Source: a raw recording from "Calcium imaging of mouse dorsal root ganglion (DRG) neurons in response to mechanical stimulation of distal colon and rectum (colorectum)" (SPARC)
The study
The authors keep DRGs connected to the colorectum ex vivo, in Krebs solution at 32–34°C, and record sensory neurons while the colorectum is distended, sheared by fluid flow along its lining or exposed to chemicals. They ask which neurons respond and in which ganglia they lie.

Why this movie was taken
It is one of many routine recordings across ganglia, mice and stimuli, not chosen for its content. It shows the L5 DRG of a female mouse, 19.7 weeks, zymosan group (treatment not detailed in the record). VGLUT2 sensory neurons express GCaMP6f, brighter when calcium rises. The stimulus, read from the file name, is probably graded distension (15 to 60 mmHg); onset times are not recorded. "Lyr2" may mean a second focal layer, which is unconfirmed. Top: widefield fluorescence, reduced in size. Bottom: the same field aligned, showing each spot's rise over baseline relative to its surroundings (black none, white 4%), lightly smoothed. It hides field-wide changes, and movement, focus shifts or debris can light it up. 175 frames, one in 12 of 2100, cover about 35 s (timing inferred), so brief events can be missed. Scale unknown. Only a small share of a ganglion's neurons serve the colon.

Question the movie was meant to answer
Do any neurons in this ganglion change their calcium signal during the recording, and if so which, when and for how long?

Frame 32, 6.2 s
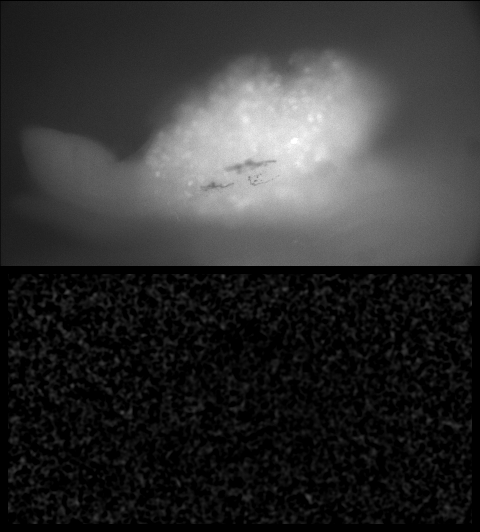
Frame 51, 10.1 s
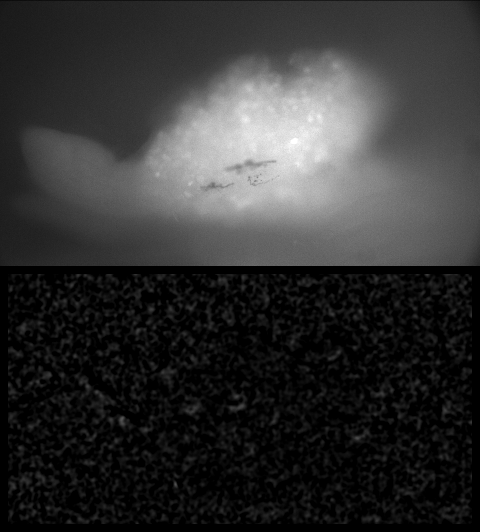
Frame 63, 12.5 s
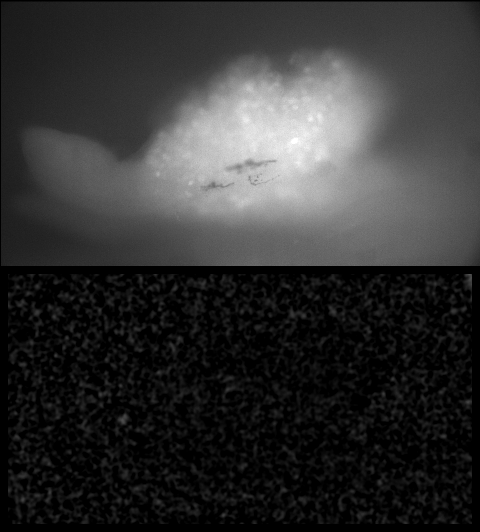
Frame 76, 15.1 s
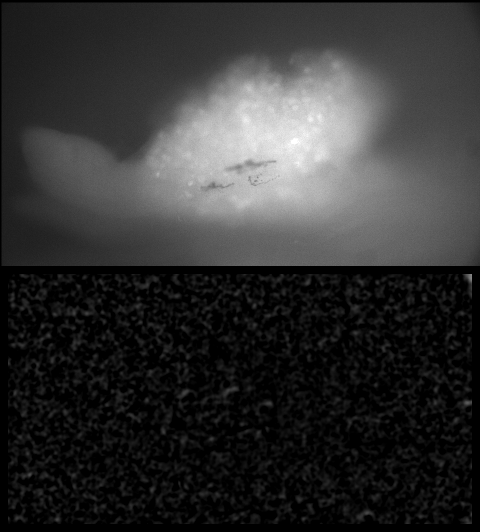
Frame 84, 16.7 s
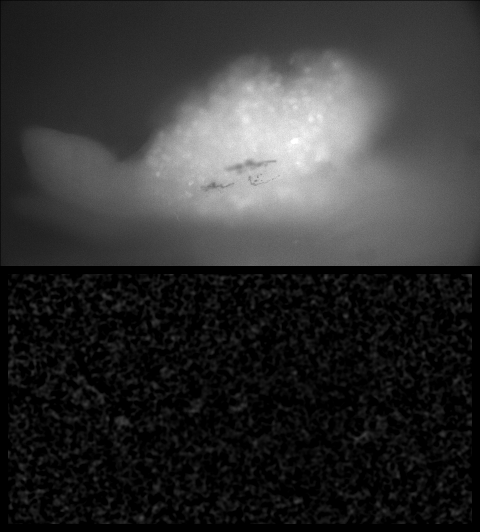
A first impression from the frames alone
Four timed, growing, held displacements act as a built-in record of the missing distension stimulus. Seen: the preparation shifts four times, with onsets near 5.2, 11.7, 18.0 and 24.5 s. Each shift is held for about five seconds and released within about 0.4 s, and each is as large as or larger than the one before. The crescents are cups at rest, nearly absent in the first hold and reversed to caps in the later three. Known: a closely matching preparation uses 5 s distension steps (PMC6513768). Inference: the distended colon pulls the ganglion through its attached nerves, so tissue motion, normally discarded by alignment, could recover stimulus onset, offset and perhaps relative size in recordings without onset times. The small gain from third to fourth step might even reflect a stiffening colon wall, but that is a guess.

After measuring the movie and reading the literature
Colon distension tugs the ganglion in four steps
In three of four distension recordings opened, the sensory ganglion shifts in four growing steps that fit the published inflation program of the attached colon, a movement artefact that the authors already describe, plot and correct.

The colon in this preparation stays attached to its ganglia, so inflating it can tug on the tissue being imaged. The first reader proposed that four held displacements record the missing distension stimulus. No pressure log is available and no nerve was slackened or cut, so the cause is inferred.

The displacements are real. Black margins step at 5.2, 11.7, 18.1 and 24.5 s, hold for about 5 s on the inferred timing, and grow from 1.8 to 2.9, 3.6 and 4.7 reduced pixels. Sparse sampling and size reduction make the steps coarse but cannot create them. Dust rings, measured without the margins, give the same graded steps. That test is not perfect: one of four rings fails to settle fully between holds, and ring-free control patches also follow the shift. The crescents are ring edges that switch side, not neurons.

The four-step staircase appears in three of four distension movies opened, including the main one, and in neither of two shear movies of the same L5 ganglion. The exception, T13, moves little and fails the test (p = 0.09), although its last two steps nearly coincide with those in L6 of the same mouse. Shear also moves the ganglion by 1-2 pixels, so it is the staircase, not motion itself, that points to distension.

After alignment a small rotation remains, growing from 0.08 to 0.17 degrees across holds in both L5 distension movies. It explains most of the extra lobe motion, so I do not claim stretching. Rotation argues against a sliding stage, but a mount moved by the device is possible. Sharpness falls by under 1% in the main holds, a slight focus change not consistent in the other L5 layer. Whether the pull comes through the nerves is untested.

The stiffening-wall idea fails: in the other L5 movie and in L6 the fourth gain is the largest, and in the main movie it is within margin rounding.

None of this is new biology. The source paper, PMC7991386, reports more than 30 µm of movement during distension or shearing, registers every frame to the first, and uses 5-s steps of 15, 30, 45 and 60 mmHg. The caption of its Figure 3C, which I could not view, says it plots the shifts of all frames in a typical distension protocol. What is left is a reuse of the shifts to time the stimulus in files that lack onset times. It works for strongly moving ganglia, remains unchecked against pressure, and the authors probably know the timing, since one program runs valves and camera. The finding is real, ordinary and already in the source paper.

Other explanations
1. Stage or table movement. Against: staircase in 3 of 4 distension and 0 of 2 shear movies; a translating stage would not rotate the field. A mount moved by the distension device is not excluded. About 4%.
2. False shifts by the alignment. Could projection or preparation have made it? The one-in-12 sampling and size reduction set the 0.2 s and 0.5-1 px coarseness but cannot make a staircase. The margins are made by alignment; dust rings give the same graded steps without them, while tissue stays in register within about 0.4 px over the ganglion. About 1%.
3. Focus change. For: sharpness falls 0.4-0.9% in the main holds. Against: no consistent fall in Lyr1_2d, and whole rings shift. A small accompaniment, not the cause. About 1%.
4. Spontaneous colon contraction. Against: shared timetable between files. About 1%.
5. Crescents as active neurons. Against: ring edges that switch side with the shift. Below 1%.
6. Stiffening wall. Against: in Lyr1_2d and L6 the fourth gain is the largest (3.7 to 4.9; 20 to 32 px). 0 of 3 movies support it; ganglion shift is no calibrated measure of the colon.

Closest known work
PMC7991386 (opened): nearest. Same preparation, group and stimulus; describes, plots and corrects this motion. Left over: using the shifts to time the stimulus in deposited files without onset times, which I did not find stated in the passages read.
PMC6513768 (opened): earlier version with 15, 30, 45, 60 mmHg in 5-s steps; says movement must stay within a few microns and uses computer-controlled valves. No shift trace in the passages read.
PMC6305597, PMC9142688 (not opened; abstract openings): general motion correction for calcium imaging, not distension.

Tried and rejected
- Phase correlation failed on an unsupported argument; replaced by gradient-based shifts.
- Automatic detection misread hold 4 because of a one-pixel flicker at 27.6 s and a slow tail; values taken from the margin trace.
- Variance test for sensor-fixed pixels gave only 27 scattered pixels; replaced by difference map and ring projection.
- Tissue stretching from extra lobe motion: rejected after the rotation fit.
- 'No steps in sharpness by eye' (first draft): corrected by measurement.
- Stiffening wall: not supported.
- Not possible here: all 2100 frames, pressure log, nerve slackening or cutting. No microns given, because the record's pixel size does not fit the file.

